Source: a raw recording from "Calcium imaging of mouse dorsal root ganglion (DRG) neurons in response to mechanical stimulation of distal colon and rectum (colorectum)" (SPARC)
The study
The collection was made to characterize how colorectal sensory neurons respond to chemical stimuli (acidic hypertonic solution, inflammatory soup) and where they lie in thoracolumbar and lumbosacral DRGs. Mechanical stimuli, distension and mucosal shear, were applied first.

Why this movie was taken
It is one of many recordings. It shows the L1 DRG of mouse 20180525 (male, 20.1 weeks, saline group), live ex vivo and still connected to the colorectum. VGLUT2 sensory neurons express GCaMP6f (brighter when calcium rises); widefield. The file name indicates mucosal shear, fluid flow along the colorectal lining; onset times are not recorded. Only a small share of a ganglion's neurons serve the colon. Top: fluorescence as deposited, reduced in size. Bottom: same field, aligned, showing each spot's rise over baseline relative to its surroundings (black none, white 6%), lightly smoothed in space and time. It hides field-wide changes; focus shifts, movement or debris can light it up, and rings or crescents during shifts are probably dust. 178 frames, 0 to 31.9 s, one kept in 18 of 3200, so brief events can be missed. Scale not recorded; the record's pixel size and frame rate do not fit this file.

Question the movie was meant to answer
Do any neurons in this ganglion change calcium during the shear recording, and if so where, when and for how long?

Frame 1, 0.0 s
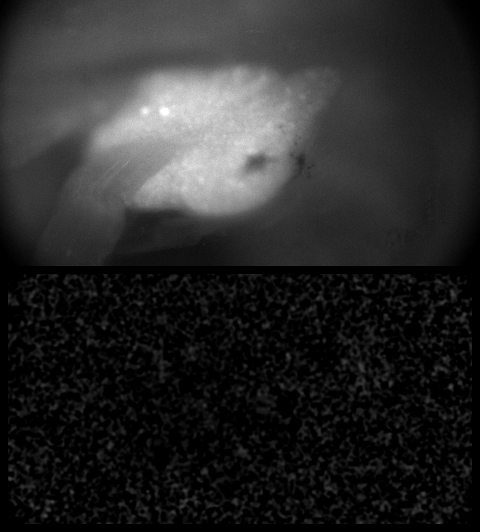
This L1 dorsal root ganglion houses the cell bodies of sensory neurons, each sending one axon branch to the periphery and another to the spinal cord. A few of its neurons serve the colorectum, alongside many that serve skin, muscle and other viscera. When fluid shears the colorectal lining, mechanically gated channels in sensitive endings should depolarize them. From other work, spikes travelling along the axon can invade the soma and open voltage-gated calcium channels; calcium then binds GCaMP6f and brightens that cell, with decay over roughly a second or less after firing stops. The recording therefore asks whether isolated somata light up, and whether they do so briefly or for as long as flow lasts.

For now the ganglion looks quiet. Densely packed VGLUT2 neurons give it a bright, grainy resting glow, while the paler, streaked bundle leaving one end is probably axons of the nerve or root. Two neighbouring spots near that end far outshine the rest, yet neither rises in the change map, so they probably reflect strong expression or chronically high calcium, as in injured cells, rather than a new response. The dark patches are probably pigment cells or residual blood. The map holds only scattered noise, inside and outside the ganglion alike.

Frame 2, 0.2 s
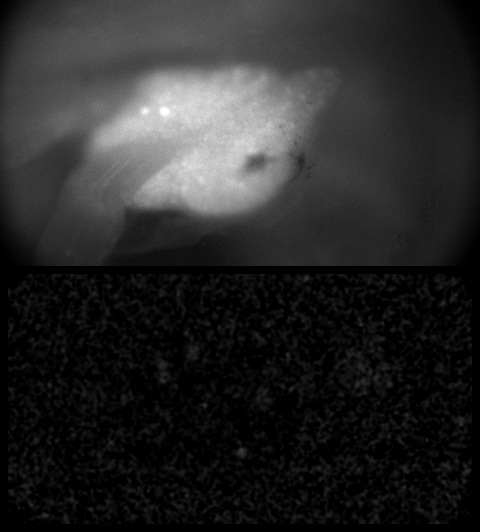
No neuron has clearly responded yet. The strongest candidate is a small, faint signal in the rounded lobe on the nerve side of the dark patch, roughly where a slightly brighter soma sits in the resting fluorescence. It is about as strong now as in the first frame, where heavier noise hid it, so this cell has not just begun to respond. Its calcium may already have been slightly raised when the recording started, and it would need to grow before it counts as a response.

Weaker patches also appear near the very bright pair and in the adjacent upper part of the ganglion. Next to such bright cells, a tiny tissue or focus shift could produce the same signal. A diffuse haze of similar strength lies beyond the ganglion's far edge, where no labelled somata are visible, so changes this weak can arise without neuronal firing. The resting glow is otherwise unchanged, and nothing yet shows that shear has begun.

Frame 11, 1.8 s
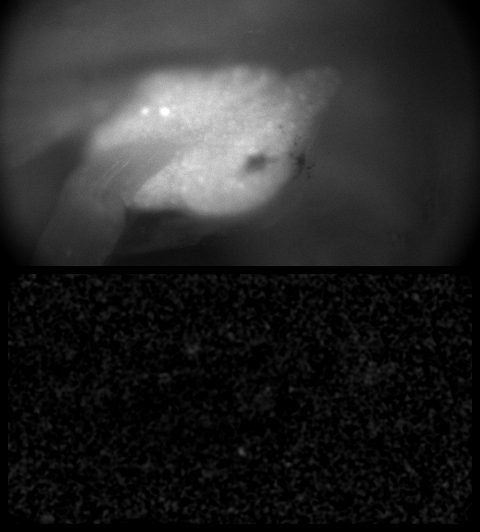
No neuron has mounted a convincing response so far, but the candidate soma beside the dark patch has held its small rise for over a second and a half, in the same place and at nearly the same strength. That persistence makes random flicker less likely. A single spike would have let calcium begin to fall by now, so the cell may be firing at a low, steady rate or simply have slightly raised calcium; a slow focus drift over this brighter cell would look the same. With no clear onset, nothing ties it to shear.

A tiny spot on the ganglion's far side, near the tapering end, brightened at about 1.1 to 1.4 s and is gone now. Such brevity would fit a short burst, but the spot is too weak to count unless it recurs. The patch beside the very bright pair became a faint ring and then faded, which favours slight movement over calcium entry. The haze outside the ganglion lingers, so persistence alone does not prove neuronal activity.

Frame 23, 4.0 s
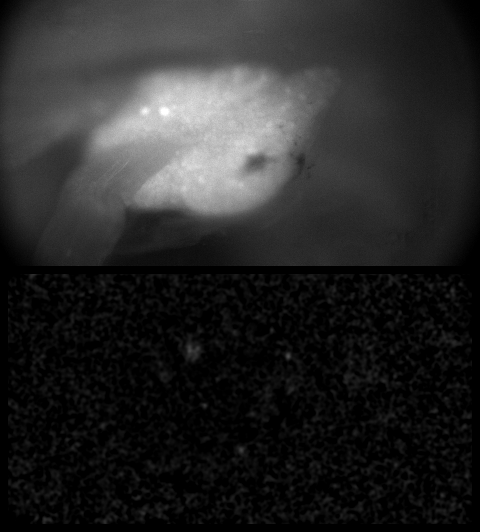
A patch in the upper part of the ganglion is now the strongest sign of rising calcium, while the rest stays near rest. It was barely above flicker at 1.8 s, began to stand out at about 2.9 s and is brightest now. This ramp is too slow for one spike; it would fit calcium building up during repeated firing. The patch is broader and more uneven than a single soma, so a blurred deeper neuron or several neighbours is possible. The whole tissue shifted very slightly and lost some sharpness from about 1.9 s, most at 2.2 s, but had settled by about 4 s. The patch kept rising as the tissue settled, so that disturbance alone does not explain it.

The tiny spot near the tapering end, which I had called gone, has returned: it reappears at 2.2 s, peaks near 2.5 s and holds on weakly. A fixed, small site that recurs suggests intermittent firing in one neuron, but its return coincides with the tissue disturbance, so it counts for less. The soma beside the dark patch wavers without growing, which looks more like an unsteady baseline than recruitment. With no marked onset, none of this can be tied to shear.

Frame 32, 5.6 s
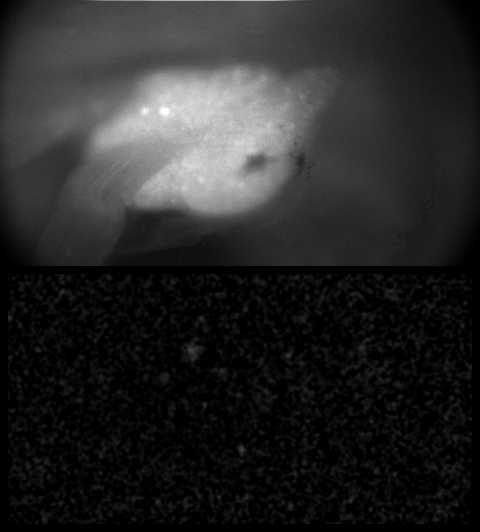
The patch in the upper ganglion has reached a plateau and is now easing off, while one brief event appears elsewhere. The patch stayed strong, or slightly stronger, until about 4.7 s; it then weakened but remains above the flicker. After a single burst, GCaMP6f would usually fade within about a second, so if this is neuronal, firing probably continued at a falling rate. Tissue position and sharpness were steady over this interval, which makes focus drift a poor explanation, though the uneven outline still fits a blurred deeper cell or several neighbours.

Near the ganglion's far margin, between the dark patch and the tapering end, a small site jumps by nearly 3% at 4.1 s and is almost gone by 5 s. It is faint, but the abrupt rise and decay over less than a second are what one spike or a very short burst should produce in a soma.

The tiny spot near the tapering end held until about 4.7 s, wavered and is now almost lost, so its apparent recurrence may be a weak signal crossing the flicker rather than separate bursts. The soma beside the dark patch keeps its small, steady signal, and the two very bright cells are flat. These sites do not change together, so nothing yet suggests a shared shear-driven onset.

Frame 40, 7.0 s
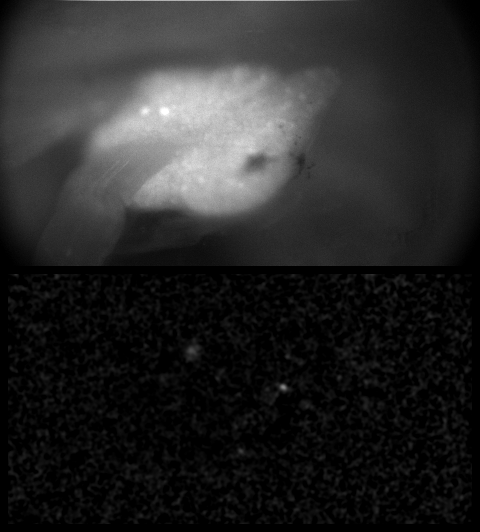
The small site near the ganglion's far margin that flickered at 4.1 s now gives the clearest neuronal response so far. Its fluorescence jumps at 6.1 s and again at about 6.7 s, each time by about 4% within a single 0.18 s step, and then sags slightly. Abrupt rises with slower falls are what spikes should produce as voltage-gated channels admit calcium and the soma then clears it. In another ex vivo colorectal preparation, GCaMP6f transients in DRG somata followed individual action potentials up to about 4 Hz (PMC6513768), so each jump here may be one spike or a very short burst. Small dark specks lie beside the site, but they stay still through the rise, and no shift of the size measured could brighten it this much.

The tiny spot nearer the tapering end returned briefly at 6.1 to 6.3 s and is fading again, which modestly revives the idea of intermittent firing there. The upper patch has held rather than continuing to ease off, and now looks rounder, more like one blurred cell. The soma beside the dark patch is essentially unchanged. Such uncoordinated changes show no population-wide onset, and none can be tied to shear.

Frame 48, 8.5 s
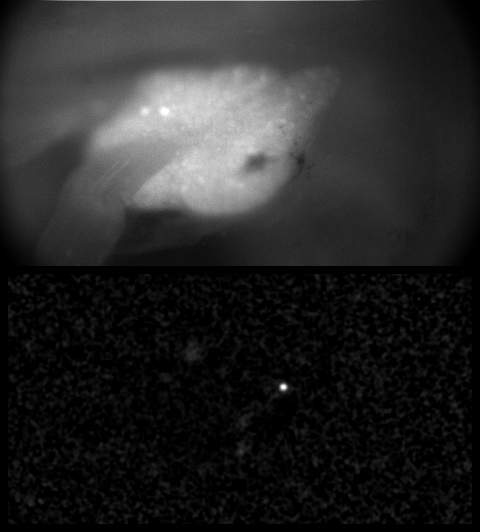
The neuron near the far margin keeps firing, and its soma now gains calcium faster than it can clear it. After sagging to 7.2 s its fluorescence jumps again at 7.4 and 8.1 s and stands about 9 to 10% above baseline now, beyond the 6% ceiling of the change map. With the jumps at 6.1 and 6.7 s, this makes a staircase with steps about 0.6 to 0.7 s apart. Because each step arrives before the last has decayed, successive spikes or short bursts at roughly 1.5 per second would add up in this way. The spot is compact and fixed, a little over half as wide as the very bright cells, which fits one small soma.

Movement is now a weak rival. The specks beside the spot hold their position and darkness throughout, and the apparent dimming of the tissue between them and the dark patch amounts to less than one per cent. The weak rise along the nearby dark patch's edge is too diffuse to assign to a cell.

The upper patch has faded and the tiny spot near the tapering end is lost, so the activation is solitary. With no marked flow onset, a shear response remains unproven.

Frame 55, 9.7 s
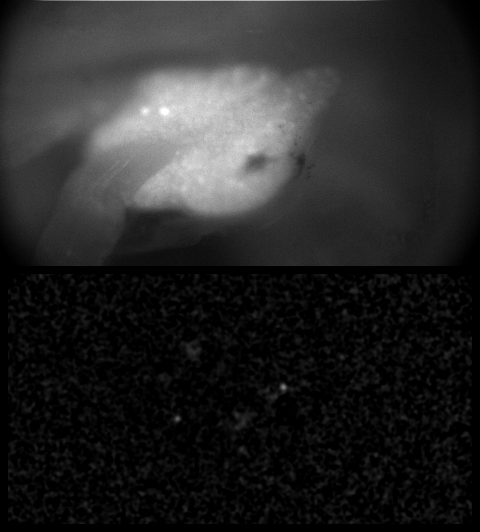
The neuron near the far margin is now clearing its calcium, so its response has entered the falling phase. Its fluorescence peaks at about 10 to 11% over baseline near 8.6 s and then falls smoothly to about 4% by 9.7 s without moving. A decay with a time constant of about 1.2 s fits firing that stopped or slowed, with pumps and buffers then removing calcium from the soma. It is of the same order as the decay of single-spike signals in other DRG neurons, about 0.7 s with a related indicator (PMC5898788). The apparent dimming beside the spot remains below one per cent and the dark specks have not moved, so a shifting speck does not explain the rise or the fall.

A second compact site appears by 9.4 s and strengthens slightly to 9.7 s, where the axon bundle meets the rounded lobe. It may be another neuron beginning to fire, but is still weak. The upper patch had not truly gone; it lingers faintly, and the rise at the dark patch's edge is diffuse, with no clear cell behind it. The two compact sites are not synchronous, and neither can be tied to shear.

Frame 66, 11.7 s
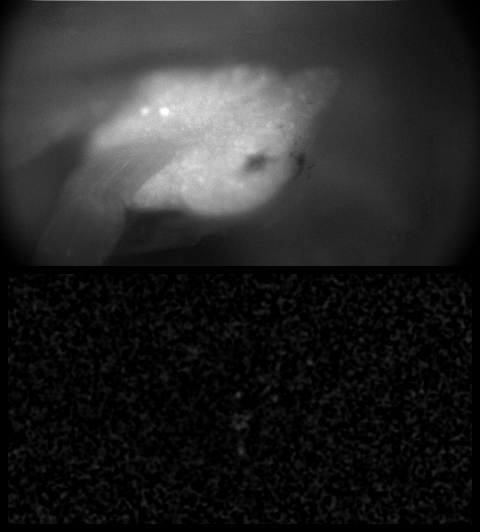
The far-margin neuron has returned to baseline, completing a solitary calcium response. Its spot keeps fading in place through 10.1 and 10.5 s, sinks into the flicker of the change map by about 10.8 s, and the underlying fluorescence is back near rest by about 11.5 s, more than five seconds after the first jump at 6.1 s. This smooth fall fits firing that stopped while pumps and buffers cleared calcium. The tissue and its dark specks stayed in place throughout, which supports calcium rather than movement.

The site where the axon bundle meets the rounded lobe did not develop into a sustained response. It weakens by 10.1 s, wavers and is lost by 11.4 s, so a brief burst is possible but unproven. The upper patch is nearly gone. Only the uneven rise near the dark patch remains, itself weakening, and no new neuron is clearly recruited. Nothing here marks when shear started or stopped.

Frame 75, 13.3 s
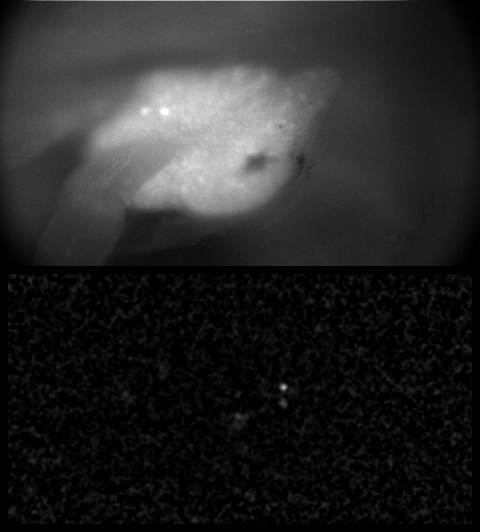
The far-margin neuron fires again, less than a second after its last calcium load had cleared. Its fluorescence jumps at 12.2 to 12.4 s, levels off and jumps again at 13.1 s, reaching about 6 to 7% over baseline; the smoothed map shows this as about 4% now. This stepwise climb repeats the pattern of the earlier staircase and fits intermittent discharge by one neuron, with each step a spike or short burst.

A companion site toward the dark patch begins to rise at about 12.6 s and becomes distinct at 13.3 s, at a little over 2%. Its rise is gradual, without jumps, so it is not a copy of its neighbour's signal. Both sites lie close to the dark specks, but the specks and surrounding tissue stay in place, so paired movement is an unlikely cause. Two neighbouring neurons with different firing, or one of them gaining calcium by a slower route, is more likely.

The uneven rise on the nerve side of the dark patch lingers weakly, and the rest of the ganglion stays quiet, with no population-wide onset to tie to shear.

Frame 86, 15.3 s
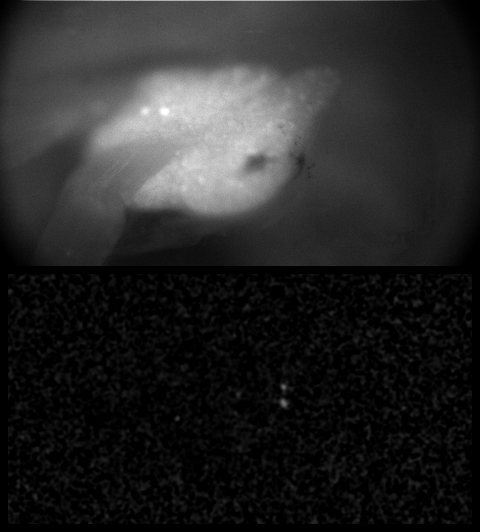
Calcium in the far-margin neuron nearer the tapering end rises and falls in repeated episodes, as in intermittent firing. After 13.3 s it decays over about a second and is almost lost by 14.4 to 14.6 s; at 14.8 s it jumps by over 3% in a single step, peaks near 14.9 s and is already weakening again. A rise this abrupt with a fall of about a second suits GCaMP6f after one spike or a short burst. Its companion never drops as far and creeps up to about 3%, strongest only now, so the two are not copies of one signal. The tissue and the specks beside them stay in place, which leaves movement a poor explanation. Two neurons with independent activity fit better.

The weak site where the axon bundle meets the rounded lobe returns by 14.4 s and persists faintly. That recurrence away from the specks modestly favours a real soma. Another spot above the dark patch peaks near 14.4 s and fades. With no common onset, shear is not implicated.

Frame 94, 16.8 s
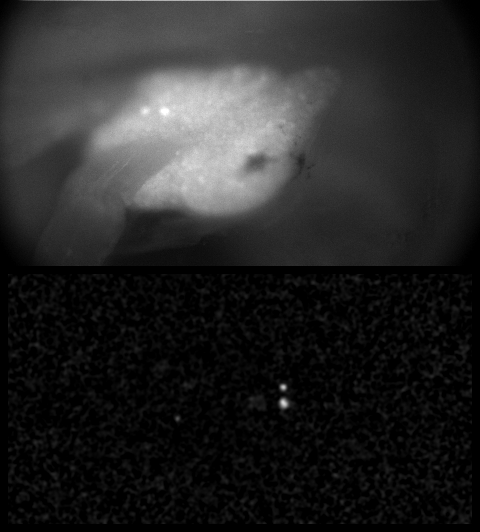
The two far-margin sites now follow clearly different calcium courses, which strengthens the case for two separately active neurons. The site nearer the tapering end climbs between 15.5 and 16.2 s to nearly 10% over baseline and has eased by 16.8 s. That fast rise and slower fall is what a short spike train should produce, as calcium enters through voltage-gated channels and is then cleared. Its companion climbs steadily through the whole interval and is strongest now, at over 6%, without the abrupt steps its neighbour shows. Firing too fast for GCaMP6f to resolve could give such a smooth ramp, and so could a slower calcium entry or release without spikes. One site rises while the other falls, and neither tissue nor specks move, so firing ranks well above movement for the first site.

A faint, broad rise appears over the dark patch at 16.6 to 16.8 s, but the tissue holds its position and sharpness, so it does not cast doubt on the companion's climb. The weak site where the axon bundle meets the lobe persists, perhaps slightly raised, consistent with low-rate firing. Activity remains confined to a few cells, and without a shear onset its cause is unknown.

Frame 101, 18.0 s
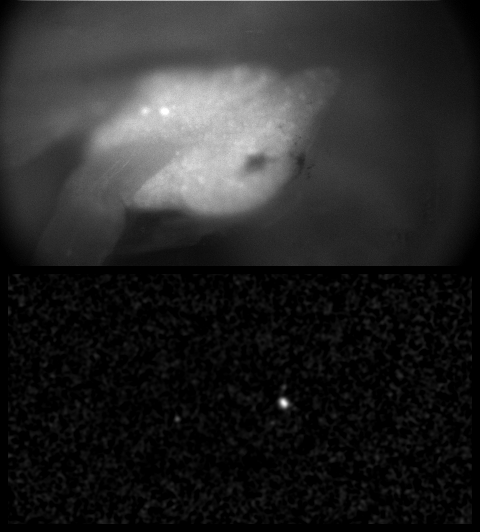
The two far-margin neurons have now separated completely: one is clearing its calcium while its companion gains more. The site nearer the tapering end falls smoothly, reaching about half its 16.8 s level within roughly half a second, and is barely above flicker by 17.7 to 18.0 s. That decay, with a time constant of about a second, suits GCaMP6f after firing stops, as pumps and buffers lower somatic calcium, and completes a fast-rise, slow-fall transient that began near 15.5 s.

The companion brightens further and reaches the top of the scale by 17.8 to 18.0 s, at nearly 8% in the fluorescence itself. A climb lasting seconds means calcium keeps entering, since a single burst would be fading; rapid firing too fast to resolve is the simplest source, but a smooth climb does not prove spikes. The broad rise over the dark patch has gone by 17.1 s without taking the companion with it. The companion is slightly elongated and somewhat wider than its neighbour, as a larger soma would be. The tissue and specks around it have not shifted, so drift is unlikely.

The weak site where the axon bundle meets the lobe persists. No wider recruitment suggests a shear onset.

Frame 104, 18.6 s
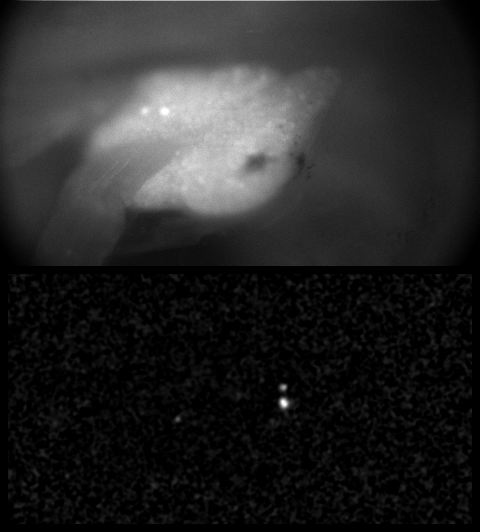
The far-margin neuron nearer the tapering end appears to fire again, only about half a second after it had nearly cleared its previous calcium load. Its fluorescence jumps by nearly 4% in one step at 18.2 s, peaks near 18.4 s at about 6% over baseline and is just starting to ease. This fits one or two spikes or a very short train. Together with its earlier rises, it looks like irregular, intermittent discharge.

Its companion stays at the top of the scale without dipping, and its fluorescence is still creeping up, now past 8%, though the clipped map hides this. Calcium entry therefore still slightly exceeds clearance. One neuron re-activating while its neighbour climbs smoothly again favours separate cells, and the steady specks make a shared or local tissue shift unlikely.

The weak site where the axon bundle meets the lobe persists unchanged. With no other neuron recruited, shear remains only a possible cause.

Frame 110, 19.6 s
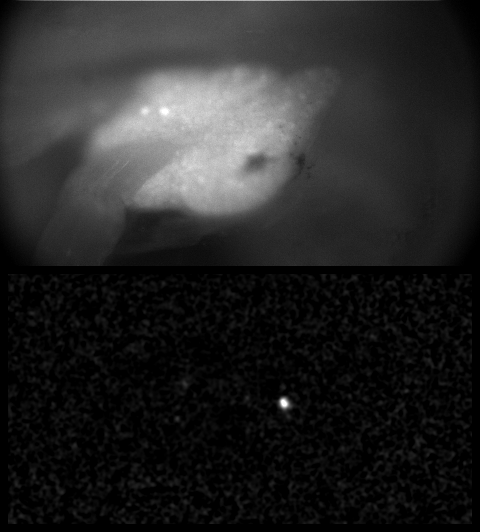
The far-margin neuron nearer the tapering end is clearing its calcium again, while its companion stays heavily loaded. The first cell's signal declines smoothly from 18.4 s, is about half gone by 18.9 to 19.1 s and is barely above flicker by 19.5 s. With no renewed rise, this fits a brief burst that was already over by 18.6 s. The decay, with a time constant a little under a second, resembles the one after 16.8 s, as expected if the same soma clears each load at a similar rate.

The companion has now been at about the top of the scale for nearly two seconds, without moving, and its fluorescence has crept up to almost 10% over baseline. Because its neighbour clears within about a second, continued calcium entry is likelier than slow clearance, although cells differ.

The weak site where the axon bundle meets the lobe fades from 19.3 s, as if its low-rate activity were ending. With no wider recruitment, shear remains unproven as the cause.

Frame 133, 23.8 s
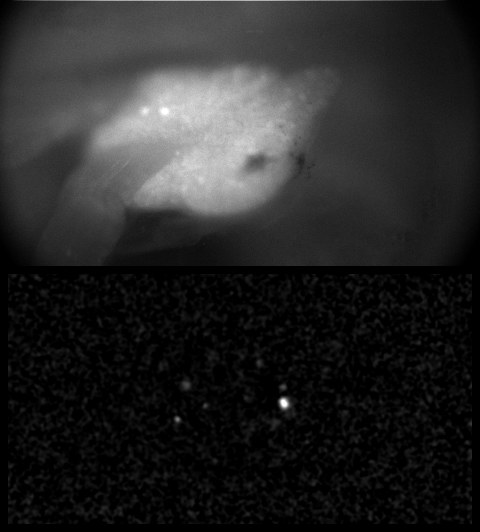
One far-margin neuron, the companion, still holds its calcium high, now for about six seconds, while its neighbour fires only isolated small transients. The companion's spot stays at or near the top of the scale without moving or spreading; its fluorescence levels off near 10% at about 20 to 21 s and has not gained since. GCaMP6f would have faded noticeably within that time after a single burst, so calcium entry probably now just balances clearance, whether through sustained firing or a slower route.

The neighbour jumps by 3 to 4% within a single step at 21.2 s and again at 23.4 s. The first event is lost by about 22.3 s and the second is still fading now. These are smaller than its earlier trains but share their abrupt rise and decay of under a second, so each is probably one spike or a very short burst.

The site where the axon bundle meets the lobe reappears by 23.1 s and is stronger now, matching a small bright spot in the resting fluorescence. My suggestion that its activity was ending was premature; intermittent low-rate firing fits better. Weak spots in the upper and central ganglion are also present, too small and slow to assign to firing. No strong common onset marks shear.

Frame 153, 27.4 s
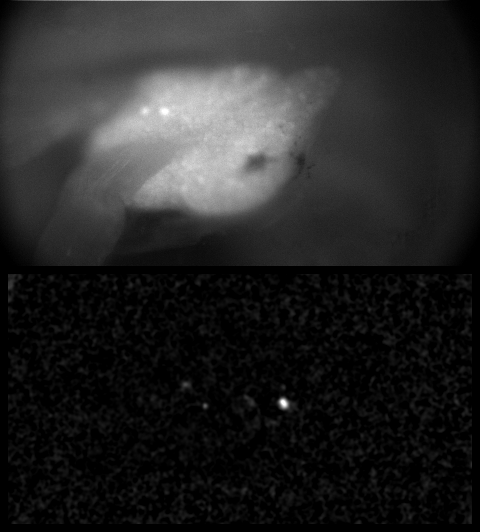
The far-margin companion still keeps its calcium high, now for nearly ten seconds, but it has begun to ebb, and its neighbour has fired once more. The companion's spot stays fixed and near the top of the scale, while its fluorescence slips from about 10% at 23.8 s to about 9% now. So slow a decline fits calcium entry that is waning rather than stopping, since its neighbour clears a load in about a second. Impaired clearance could look similar.

The neighbour jumps by more than 4% in a single step at 27.0 s and is fading fast by 27.4 s, so it seems weak in the frames shown. That abrupt rise and quick fall again fit one spike or a very short burst.

The site where the axon bundle meets the lobe fades from about 24.1 s, is lost by about 26 s and does not return. A weak site in the upper ganglion, near the very bright pair, strengthens until about 25.1 s, stays raised past 25.6 s and then fades; low-rate firing is possible. A smaller central spot is clearest in the last half second. A faint crescent lies near the dark patch, of the kind slight movement or dust can produce. These sites change at different times, so none marks shear.

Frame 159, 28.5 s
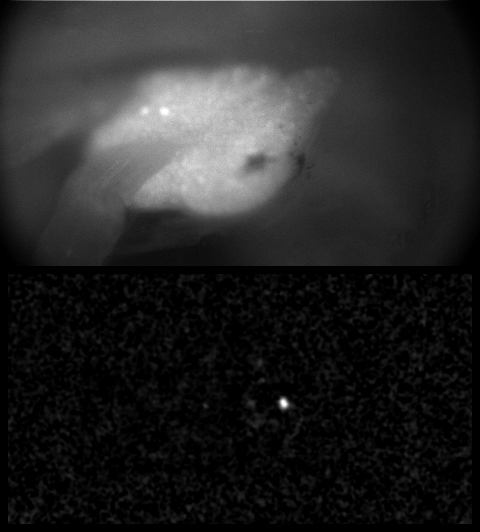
The far-margin companion neuron is still heavily loaded with calcium, while the weaker sites elsewhere in the ganglion fall quiet. Its spot has stayed fixed at or near the top of the scale for about ten and a half seconds, and its core is as broad as at 27.4 s. Its fluorescence, however, is now near 9%, below the 10% or so it reached at about 21 s, so entry no longer quite keeps up with clearance. A displaced speck would not explain this: the dark specks nearby have neither moved nor faded, and the rise and decline are both gradual.

The neighbour's transient of 27.0 s has decayed to rest. The central spot weakens through 28.1 s and is barely above flicker now. The site near the very bright pair was still faintly present at 27.4 s and is lost by about 28.1 s. Faint, broken patches around and above the dark patch remain too weak and uneven to call neurons. Nothing marks shear.

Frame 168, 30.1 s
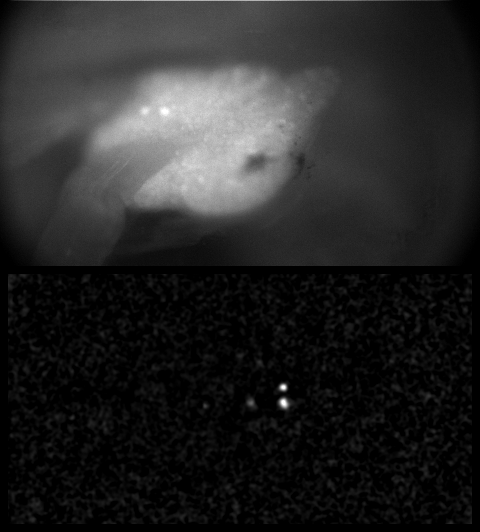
The far-margin neuron nearer the tapering end is loading with calcium again, after nearly ten seconds with only isolated small transients. Its fluorescence steps up at 28.8 s, again at 29.5 s and again at 29.9 s, standing about 9% over baseline now, where a small bright point also shows among the specks in the resting fluorescence. As in its first staircase, successive spikes or short bursts appear to arrive before the previous load has cleared, here with the interval shortening, so calcium accumulates. Its companion stays fixed and near the top of the scale, so neither a shared tissue shift nor a local one, with the specks unmoved, explains this well.

One of the patches above the dark patch has strengthened since 28.5 s into a compact but weak site; low-rate firing there is now plausible. The small central spot returns from about 29.0 to 29.6 s and fades again. The loose overlap of these rises could reflect a common stimulus, but with so few cells and no flow marker it does not establish a shear response.

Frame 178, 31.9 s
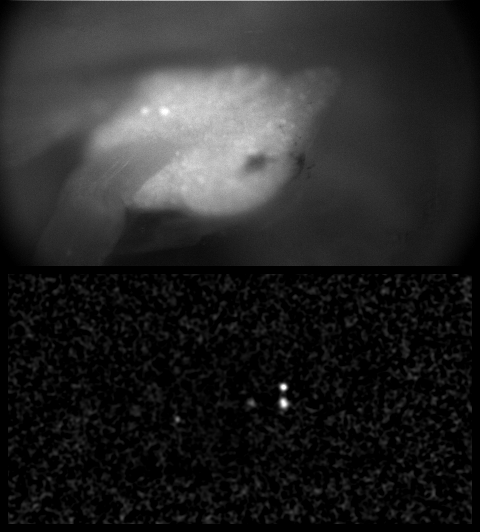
The far-margin neuron nearer the tapering end keeps its calcium high to the end of the recording, probably by firing in more than one train. Its fluorescence peaks at about 13% over baseline near 30.6 s, its largest load of the recording. It sags to about 7% by 31.5 s, then jumps by over 3% in one step at 31.7 s, as if clearance briefly outpaced entry before spikes resumed. Its companion stays near the top of the scale, now for nearly fourteen seconds, though its fluorescence has ebbed to about 8%, a fifth below its maximum near 21 s; its full decay is never seen.

The weak site above the dark patch persists, dipping slightly, and the site where the axon bundle meets the lobe returns from about 31.5 s. The central spot lingered to about 31.0 s, longer than I implied.

Overall, one far-margin neuron probably fired intermittently from about 4 to 6 s onward, in abrupt steps that decay over about a second. Its companion gained calcium smoothly from about 12.6 s and never cleared it. The tissue stayed still enough to make movement an unlikely cause for either. Their differing time courses and the unknown flow timing leave shear unproven as the cause.

